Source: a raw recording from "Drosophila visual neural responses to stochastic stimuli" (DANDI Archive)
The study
The authors image neurons of the motion-detection circuit in the optic lobe of living fruit flies viewing visual stimuli. They alter ion channel expression in single cell types to ask how the timing of excitatory and inhibitory inputs relates to the speed tuning of motion detection. The direction-selective T4 cells receive excitation from Mi1 and Tm3 and inhibition from Mi4 and CT1.

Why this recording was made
It belongs to a set comparing Mi1 neurons in control flies and in flies with RNAi against different channels or receptors. Here a female carries RNAi against the potassium channel slowpoke in Mi1. Mi1 neurons express GCaMP6f (brighter when calcium rises), imaged by two-photon at 930 nm. One greyscale panel; scale not recorded. 195 frames, each averaging 4 raw frames, about 0.31 s apart, spanning 0 to 59.69 s of clip time at the stated 13 Hz (a series header says 3 Hz, taken to be an error). It is an excerpt (raw frames 6155-6934 of 11577). Averaging blurs fast changes. The stimulus during the clip is not stored; stripes or uniform flicker are probably stray stimulus light. Frames appear already motion-corrected, which can leave black margins and jumps; bleaching is uncorrected; contrast is fixed; the picture may be rotated or mirrored.

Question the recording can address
Does fluorescence in the Mi1 neurons change over the minute, and if so where, when, and together or separately across the field?

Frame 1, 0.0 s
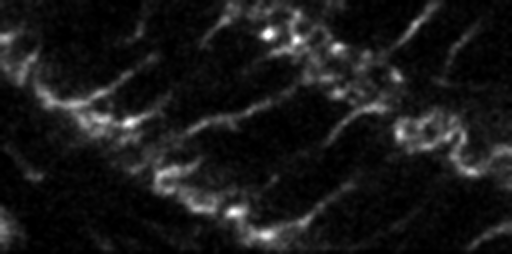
Mi1 neurons are columnar interneurons of the medulla, one per visual column, so neighbouring cells sample neighbouring points in space. From other work, each has a cell body outside the neuropil and an axon running inward, with arbors in layers M1, M5 and M9–10. Light increments relieve inhibition driven by L1, Mi1 depolarizes with a graded response, calcium enters, and its terminals release acetylcholine onto T4 dendrites in M10. Slowpoke is a calcium-activated potassium channel that would normally help repolarize the cell, so knocking it down may prolong or enlarge the calcium response; one fly without a control cannot show that.

Here the arbors form two roughly parallel bands of knotted, varicose neurites, joined by thin oblique axon segments that cross the largely unlabelled space between them. The bands are probably two of the Mi1 layers, perhaps M5 and M9–10, though the frame alone does not settle which. Axons that stop abruptly have probably left the optical plane. GCaMP6f is brightest in scattered varicosities and dimmer along the axons, but this mixes calcium with indicator amount and neurite thickness, so bright spots are not necessarily active synapses. This frame is a starting reference; whether the columns are at rest or responding needs later frames.

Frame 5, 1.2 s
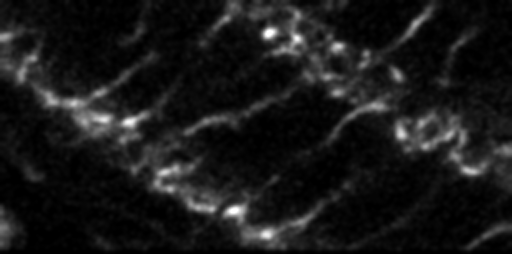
The Mi1 neurons show no clear calcium response over this first 1.2 s: the varicosities that were brightest in both bands stay brightest, and neither band rises or falls as a whole. GCaMP6f signal in the hooked arbor and its neighbours shifts slightly from frame to frame, but without a steady direction.

What differs most is which stretches of axon can be followed. By 1.2 s one axon leaving the upper band is traceable further toward the lower band, another faint process extends from a bright varicosity, and some diffuse arbor between them looks sharper. Calcium spreading along an axon should brighten a long stretch together, but here short stretches of the same axon fluctuate independently, by about as much as photon counting allows. Thin Mi1 neurites hold little GCaMP6f, so noise alone can join or break them, and these changes report neither calcium nor movement of the neurite. The columns are therefore either at a steady calcium level or changing too little or too fast to resolve after averaging.

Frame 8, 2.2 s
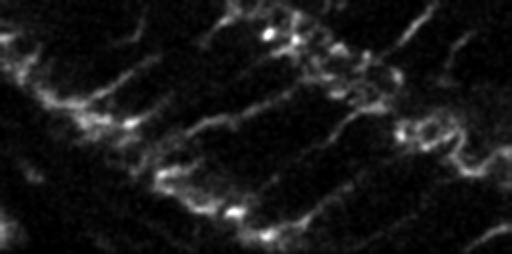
The Mi1 columns still show no resolvable calcium response: across this second neither layer brightens or dims as a whole, and the brightest varicosities keep their places. In the hooked arbor, the bend joining its two limbs nearly disappears at 1.5 s and is bright again at 1.8 s, while both limbs stay visible. A calcium change lasting only one averaged frame and confined to a short bend is unlikely. The swing is hardly larger than the photon noise of so thin a neurite, and the tissue image is also displaced within the plane at 1.5 s, so the bend need not have left the optical section.

The same caution fits an axon between the layers that becomes traceable over more of its length by 2.2 s without a matching rise in its arbors. A few varicosities in the lower band look slightly dimmer than at 1.2 s, but within the frame-to-frame flicker. Steady signal does not mean silent cells: graded neurons such as Mi1 can hold a tonic calcium level, and GCaMP6f brightness alone cannot reveal what that level is.

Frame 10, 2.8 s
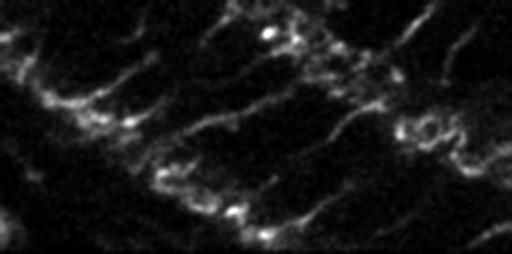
The Mi1 neurons still give no calcium response that stands out: the brightest varicosities in both layers hold their level through 2.8 s, and neither layer rises or falls together. What changes is how far thin neurites can be followed, and it goes in opposite directions in different columns. One long axon looks more continuous into the lower band, while a neighbouring axon fades midway and another loses part of its faint length. The upper limb of the hooked arbor resolves into a beaded branch with a distinct tip at 2.8 s, without its connected lower limb brightening. Independent photon noise in each thin process produces just such a mixture, so it is evidence for neither calcium entry nor a tilt of the tissue.

The view does suggest anatomy. A faint process from the upper band now reaches toward the neurite leaving a bright lower-band varicosity, so these are probably two arbors of one Mi1 cell, though the link is too dim to be certain.

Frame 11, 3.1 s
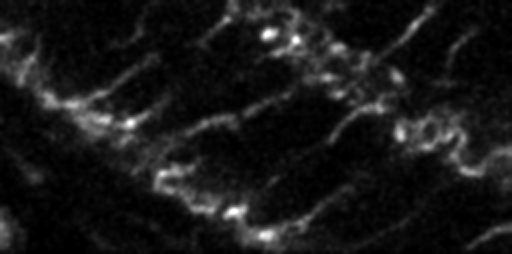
The Mi1 neurons still show no resolvable calcium response at 3.1 s: the brightest varicosities in both layers hold their level, and the neurites that change do so in opposite directions. The long axon now has a short dark break midway, while the stretch right beside the break is unusually bright. Calcium falling in an axon should dim it gradually along its length. A narrow gap next to a bright spot, in a process this thin, is what photon noise gives and need not mark a bend leaving the optical section. Meanwhile a faint axon below the lower band's last bright arbor can be followed further, another now joins the upper band, and a thin process leaving that band nearly vanishes. In the hooked arbor, the upper limb's tip fades but the bend stays clear.

The faint link between an upper-band axon and the lower-band neurite persists, which modestly supports the earlier suggestion that they belong to one Mi1 cell.

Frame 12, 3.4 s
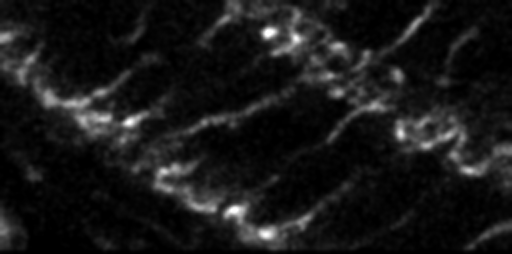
The Mi1 neurons still show no resolvable calcium response at 3.4 s, since the brightest varicosities in both layers keep their level and neither layer shifts as a whole. The dark break in the long axon has closed within one frame, and the axon now runs continuously from the upper band to the edge of the lower one without its arbors brightening. A gap lasting a single averaged frame argues against a local loss of calcium and fits photon noise in a thin process. The faint axon beyond the lower band's last bright arbor meanwhile loses much of its traceable length, which needs no other explanation.

The dim link between the upper-band axon and the lower-band neurite is now easier to follow, with fewer gaps. One noisy view adds little, so a single Mi1 cell supplying both arbors remains probable, and crossing neurites remain possible.

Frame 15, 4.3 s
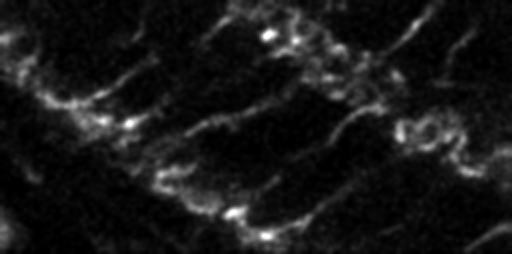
The Mi1 neurons still show no shared calcium response through 4.3 s, but two neighbouring groups of lower-band arbors have begun to drift apart. The hooked arbor's cluster is about 5% dimmer than in the first two seconds, while the pair of bright varicosities further along the band is about 5% brighter. Each group changes as a block and keeps its shape. A small difference in calcium between neighbouring columns would do this, but so could a slight local change of depth, and the signal alone does not separate them.

Thinner processes change only within photon noise. The axon leaving the lower band's upper-left arbor looks longer, and the neurite from the bright varicosity just below it lengthens at 3.7 s and then fades along its outer part, with that varicosity bright throughout.

The dim link between the upper-band axon and the lower-band neurite weakens at 3.7 s but is traceable again along the same path by 4.3 s, which modestly supports a single Mi1 axon; its continuity is still not proven.

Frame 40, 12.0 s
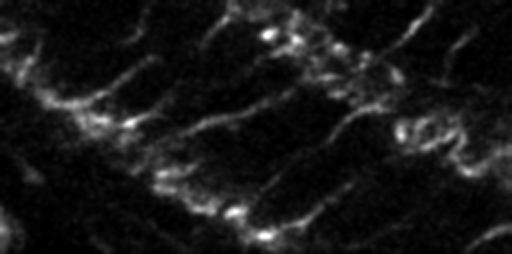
The Mi1 neurons show no shared calcium response between 4.3 and 12.0 s: neither layer rises or falls together, and the brightest varicosities remain bright. From about 4.5 to 6.5 s the dark background flickers evenly, probably stray stimulus light, yet both layers stay within about half a percent of their level, so the cells in this plane do not visibly answer it.

The local difference already present persists. The hooked arbor's cluster settles about 7% below its level in the first seconds, while the bright varicosity pair stays about 4–5% above its own. One varicosity at the edge of the ring-shaped arbor looks bright at 10.8 s and less so by 12.0 s, within the usual noise of single frames.

The dim link between the upper-band axon and the lower-band neurite looks nearly continuous at 12.0 s, but it is no brighter than on average. A faint trace lies along most of the path throughout, so its apparent breaks are mostly noise, and one Mi1 axon supplying both arbors stays likely without being settled by this view.

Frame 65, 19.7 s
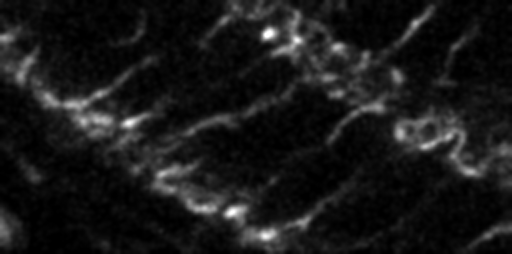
The Mi1 neurons show no shared calcium response between 12.0 and 19.7 s: neither layer rises or falls as a whole, and the brightest upper-band varicosity holds its level. A second bout of even background flicker, probably stimulus light, runs from about 14 to 18 s, again with less than 1% change in either layer. The clearest local change is in the pair of bright varicosities in the lower band, which with their joining neurites lose about 5% by 19.7 s while the hooked arbor's cluster stays level. A small calcium fall in those columns or a slight local change of depth would both fit.

In the ring-shaped arbor, the edge varicosity and the winding neurite brighten and soften from frame to frame within photon noise.

The link between the upper-band axon and the lower-band neurite looks broken, with a small bead on its path. The bead is a constant feature and the dimmer stretch beside it comes and goes with noise, so the bead is probably part of an axon, and a single Mi1 axon remains likely but unproven.

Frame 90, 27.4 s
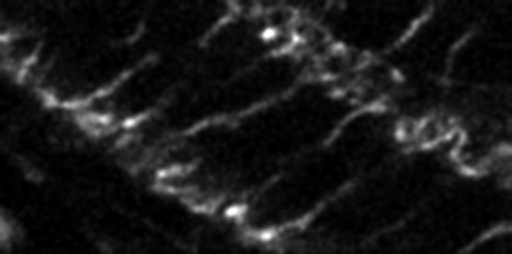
The Mi1 neurons still show no shared calcium response between 19.7 and 27.4 s: neither layer rises or falls as a whole, and the brightest varicosities in both stay bright. The clearest local change involves two neighbouring lower-band arbors together. From about 25 s the hooked arbor's cluster and the cup-shaped arbor beside it each lose about 5%, while the bright varicosity pair does not follow. Both arbors dim as blocks, with their outlines unmoved, so a small calcium fall confined to one or two columns is possible, and a local change of depth equally so. The dip overlaps a new bout of background flicker, but earlier bouts did not consistently dim these arbors, so it cannot be called a response.

The ring-shaped arbor's loop opens and closes only within noise.

The isolated bead on the dim link appears as a short oblique neurite in several frames, pointing toward the bright lower-band varicosity. This supports the bead as part of an axon, but a dim gap still separates it from the upper-band axon.

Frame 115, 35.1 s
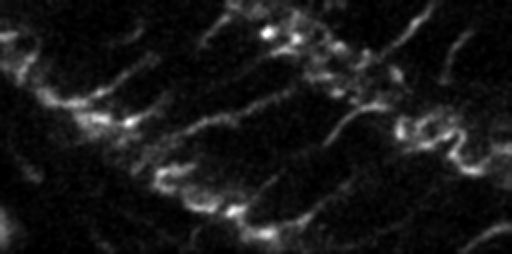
The Mi1 neurons still show no shared calcium response between 27.4 and 35.1 s: neither layer rises or falls as a whole, and the brightest upper-band varicosity and its counterparts in the lower band stay bright. The hooked arbor's cluster and the cup-shaped arbor beside it return to near their former level by about 30–31 s, so their dimming lasted only some five seconds. A reversible dip of a few percent in adjoining arbors fits a small local calcium change as well as it fits tissue shifting and returning. A bout of background flicker that begins near 33 s brings no rise in either layer.

Where the long axon meets the lower band, its diffuse terminal contains several faint strands, so this axon probably branches there. The axon from the lowest bright arbor is now about 10% dimmer along its outer part than in the first 20 s, a slow fade its arbor does not fully share. The short neurite on the dim link is about 10% brighter than before, along the same path, modestly favouring one Mi1 cell.

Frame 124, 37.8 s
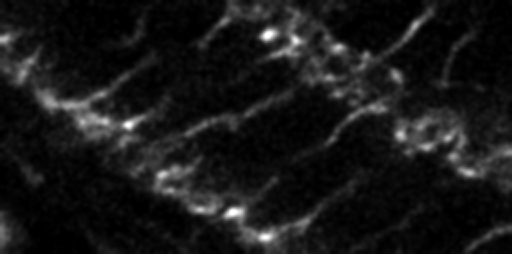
The Mi1 neurons still show no shared calcium response between 35.1 and 37.8 s: neither layer changes by more than about 1–2%, and the brightest varicosities in both hold their level. The background keeps flickering until about 38 s, probably with stimulus light, and the cells in this plane still do not visibly follow it. In the lower band, the compact arbor beside the long axon's neighbours looks dimmer and more diffuse at 37.8 s, but it was still bright at 37.5 s and the adjacent bright varicosity does not follow, so this is not a calcium decline that can be trusted. A small tuft just below that varicosity is often distinct, and is probably a side branch of a terminal.

The winding neurite beside the ring-shaped arbor and the hook's bend look more broken by 37.8 s, while a faint axon below the lower band is easier to trace. These are single-frame differences within photon noise. The short neurite on the dim link keeps its place with no lasting change, consistent with a real axon segment, though the stretch beyond it stays very dim.

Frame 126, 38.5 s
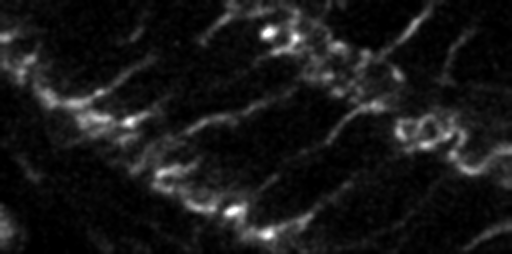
The Mi1 neurons still show no shared calcium response between 37.8 and 38.5 s: the brightest varicosities in both layers hold their level, and neither layer rises or falls as a whole. Fine branches look clearer at 38.5 s. The long axon's diffuse ending shows an oblique strand running toward the outer edge of the lower band, compatible with the earlier idea that it branches or continues there. A faint process also appears beyond the compact arbor nearby, a small bead stands out on the neighbouring axon, possibly a varicosity, and the ring-shaped arbor separates into adjoining loops. None of this comes with brighter arbors. The tissue image also jumps sideways within the plane between these frames, by up to about one imaging pixel, so changed outlines need neither calcium entry nor a different depth.

The short neurite on the dim link looks shorter at 38.2 s and longer at 38.5 s, within the noise of so faint a process, so it adds little about whether one Mi1 cell runs there.

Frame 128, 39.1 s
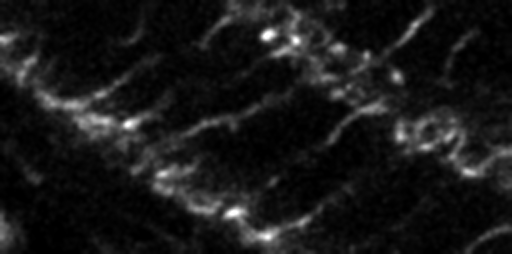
The Mi1 neurons still show no shared calcium response between 38.5 and 39.1 s: the brightest varicosities in both layers hold their level, and neither layer rises or falls together. The fine branches that had just come into view largely fade again. The process beyond the compact arbor is lost by 38.8 s, so that branch is less secure than the last note implied. The tuft below the bright varicosity blurs by 39.1 s without that varicosity dimming, and the long axon's oblique strand shortens to a stub at the band's outer edge.

In the upper layer, an incoming axon looks traceable deeper into the arbors. Losses in one place and gains in another within half a second are what photon noise gives, helped by another jump of almost one imaging pixel within the plane, and say nothing about calcium leaving the terminals. The bead on the axon beside the compact arbor persists, modestly supporting a varicosity. The short neurite on the dim link keeps about its usual brightness, so its bead-like look does not mark a real gap opening.

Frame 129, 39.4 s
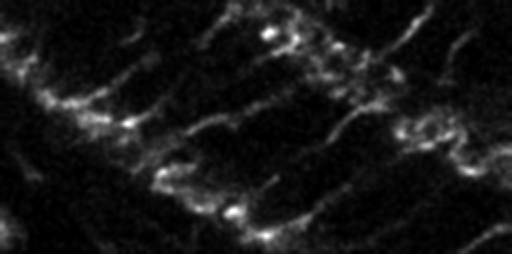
The Mi1 neurons still show no shared calcium response at 39.4 s: the brightest varicosities in both layers keep roughly their level, and neither layer rises or falls as a whole. Within one frame, the hooked arbor's bend seems to rejoin its two limbs without both brightening, and the neurite from the bright lower-band varicosity can be followed further while that varicosity stays about the same. The long axon's stub at the band's outer edge becomes thinner and dimmer, and the cup-shaped and ring-shaped arbors lose their crisp loops. These changes in neighbouring columns are no larger than single-frame noise, with a further small in-plane jump of the tissue, so they report neither calcium nor depth.

The short neurite on the dim link is again clear along its usual path. It is a constant if faint Mi1 process, but the very dim stretch beyond it leaves its connection to the upper-band axon unproven.

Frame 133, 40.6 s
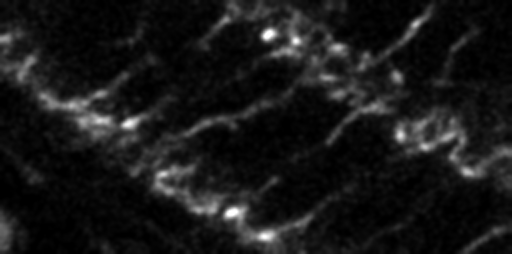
The Mi1 neurons still show no shared calcium response between 39.4 and 40.6 s: the brightest varicosities in both layers keep their level, and neither layer rises or falls together. The long axon is traceable into the upper layer's arbors, as a nearly unbroken strand by 40.6 s, without those arbors brightening. This agrees with its steady course through the clip so far and supports one Mi1 axon running between the two layers. Its diffuse ending in the lower band breaks up at 39.7 s, leaving an isolated spot, then returns as faint strands, without any loss of total signal there, so that fragmentation was not a calcium decline.

Meanwhile the neurite from the bright varicosity nearby looks shorter while the varicosity stays bright, which is within the noise of so thin a process. The hook's bend stays joined throughout. The short neurite on the dim link weakens around 40.3 s and returns, with a faint trace beyond it toward the upper-band axon, but the connection is not secure.

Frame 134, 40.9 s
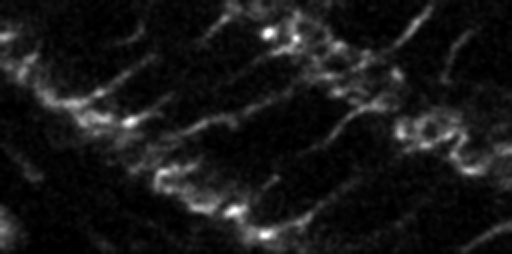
The Mi1 neurons still show no shared calcium response at 40.9 s: the brightest varicosities in both layers stay near their previous level, and neither layer rises or falls as a whole. Several thin processes look easier to follow. The neurite from the bright lower-band varicosity regains its outer length and shows a short side spur, possibly a branch, while the varicosity itself does not brighten. The long axon, by contrast, looks dimmer toward the upper layer, and an axon entering that layer loses its visible connection to the arbors. The hook's bend sharpens while its lower limb separates into a bead. The tissue image has jumped most of an imaging pixel within the plane since 40.6 s, and each swing is within photon noise, so these mixed changes reveal neither calcium entry nor a depth shift.

The upper-band axon seems to extend further along the dim link toward the short neurite, which stays in place. One Mi1 cell remains likely there, though a single noisy frame does not narrow the real gap.

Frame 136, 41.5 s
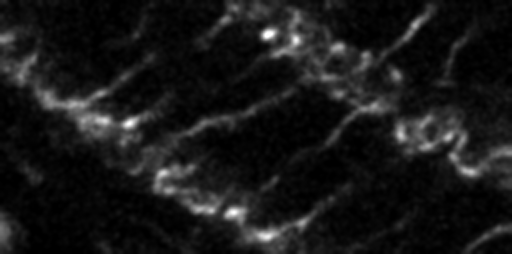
The Mi1 neurons still show no shared calcium response between 40.9 and 41.5 s: the brightest varicosities in both layers stay bright, and neither layer rises or falls as a whole. The lowest bright arbor's varicosity looks somewhat softer at 41.5 s, but its neighbour does not follow. The long axon is again nearly unbroken up to the upper layer, and the axon entering that layer regains its link to the arbors, without those arbors brightening. Meanwhile the neurite from the bright lower-band varicosity looks weaker along its outer part and its side spur blurs, so that spur is not a secure branch. All of these stay within single-frame noise.

On the dim link, a faint, nearly continuous line joins the short neurite to the upper-band axon at 41.5 s. It follows the same path as at 12.0 s, but its brightness is close to average. The recurring path supports a real neurite, more than the moment of its appearance does. One Mi1 axon remains likely, unproven.

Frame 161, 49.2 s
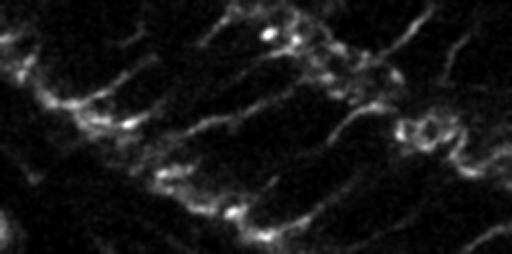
The Mi1 neurons still show no shared calcium response between 41.5 and 49.2 s: the brightest varicosities in both layers hold their rank, and neither layer rises or falls as a whole. Neighbouring lower-band arbors, however, move in opposite directions for several seconds. The base of the hooked arbor's upper limb brightens by about 10% from about 44.0 s, its cluster as a whole by about 3%, and both are back near their previous level by about 48 s. Meanwhile the cup-shaped arbor and the bright varicosity beside it lose about 4% from about 43.5 s and are still low at 49.2 s. Small separate calcium changes in adjacent columns are possible, and a local shift of tissue also fits. The start overlaps background flicker that is probably stimulus light, but the same arbors did not change this way in earlier bouts, so no response is shown.

The long axon's ending and a second thin axon in the upper layer vary only within noise. The dim link is weak at 49.2 s, leaving a small bead on its path. One Mi1 axon remains likely but unproven.

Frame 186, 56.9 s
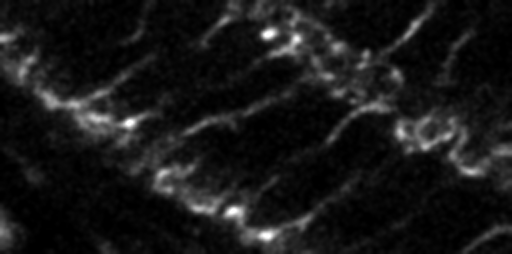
The Mi1 neurons still show no shared calcium response between 49.2 and 56.9 s: the brightest varicosities in both layers hold their rank, and neither layer rises or falls as a whole. The cup-shaped arbor and the bright varicosity beside it regain the 4–5% they had lost by about 50 s, so that change was reversible. The hooked arbor's upper limb no longer stands out, which shows that its earlier brightening was transient, without telling whether calcium or tissue movement caused it. Background flicker from about 54 s again brings less than 1% change in either layer.

In the upper layer, the incoming axon reaches deeper among the arbors at 51.7 s and looks faint at 55.7 s. These swings ride on a slow gain in that stretch over the clip, so a gradual change in what the optical section includes is likely there. By 56.9 s a thin curved neurite seems to join the varicosity beyond it, while the ring-shaped arbor's loop blurs and sharpens within noise.

The dim link is traceable at 51.7 and 55.7 s along the same path, at about its average brightness, so one Mi1 axon is still likely but unproven.

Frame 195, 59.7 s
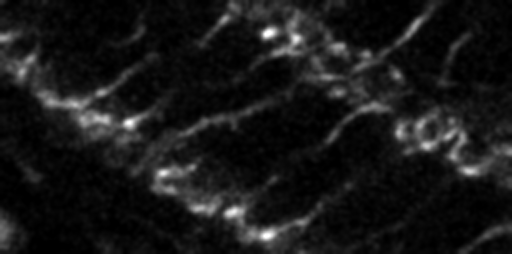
The Mi1 neurons end the clip without a shared calcium response: between 56.9 and 59.7 s the brightest varicosities in both layers stay bright, and neither layer rises or falls as a whole. The incoming upper-layer axon runs past a small varicosity and deeper among the arbors at 59.7 s, while the thin curved neurite noted at 56.9 s is largely lost by 57.2 s, so its connection to the varicosity beyond is not secure. The dim link remains incomplete, so a single Mi1 axon there is still likely but unproven.

Over the minute both layers fade by about 4%, as bleaching would do, though a small calcium fall cannot be excluded. On top of this, neurites change slowly in opposite directions. The long axon loses about 12%, the ring arbor's edge varicosity about 15% and the lowest arbor's axon about 20% of its outer signal, while the incoming axon's inner stretch gains about 15%. Such mixed trends in neighbouring processes suggest a slow tilt or depth drift. No lasting calcium change can be claimed. Brief graded responses could still be hidden by averaging, and this says nothing definite about slowpoke loss.

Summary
Mi1 neurons are columnar cells of the medulla. From other work, they depolarize in a graded way to light increments, and calcium entry drives acetylcholine release onto T4 dendrites. Slowpoke, a calcium-activated potassium channel, would normally help repolarize them. Here GCaMP6f shows two arbor layers, probably M5 and M9–10, joined by thin axons.

From 0 to 59.7 s the two layers never rose together. Each faded by about 4%, with about 1% scatter, and bright varicosities largely kept their rank. Small groups of lower-band arbors did change separately over seconds. The hooked arbor's cluster fell about 7% between the first seconds and 4–10 s, and dipped 5% with the cup-shaped arbor at about 25–30 s. The hook rose slightly at 44–48 s while the cup fell 4%. Over the whole minute some thin processes lost 12–20% and others gained about 15%, probably from slow depth drift. Frame-to-frame gaps, such as the long axon's break at 3.1 s and the hook's bend at 1.5 s, are no larger than photon noise and small in-plane jumps allow, and report neither calcium nor depth.

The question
Largely answered for this plane. There is no resolvable shared response: apart from a slow 4% fade, which bleaching could explain, the layers vary by only about 1%. Local changes of about 3–8% occur separately in neighbouring lower-band arbors, as at 0–4, 25–30 and 44–49 s. They look like whole arbors brightening or dimming, so small column-specific calcium changes are possible, but a local shift of depth would look similar. The dark background flickers in bouts about ten seconds apart, probably stray stimulus light, and neither layer follows it by more than about 1%. Other Mi1 recordings of this set, averaged the same way, swing by tens of percent, including a control fly and another with slowpoke RNAi. Responses of that size would have been seen here, though weak or very brief ones could be missed. Since the other slowpoke-RNAi fly does respond, the quiet here is not evidence of a slowpoke effect.

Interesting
First, these Mi1 cells stay nearly flat while a stimulus was probably running. Their receptive fields may lie off the screen, the fly may have been unresponsive, or calcium may be held at a steady level. The flatness is secure and its cause is a guess. A full-field flash with the stimulus times stored, or mapping receptive fields in the same plane, would separate these.

Second, neighbouring lower-band arbors drift apart by a few percent for seconds. The changes exceed noise, but I cannot tell local calcium from local depth. A calcium-insensitive red marker in the same cells, or fast imaging of several planes, would decide.

Third, the dim link between the layers is present in averages of each third of the clip, apart from one very dim short stretch just above the short neurite, where the two pieces do not line up exactly. One Mi1 axon probably runs there and reaches the lower band beside a bright varicosity, but two passing neurites remain possible. A z-stack with sparse labelling would trace it.

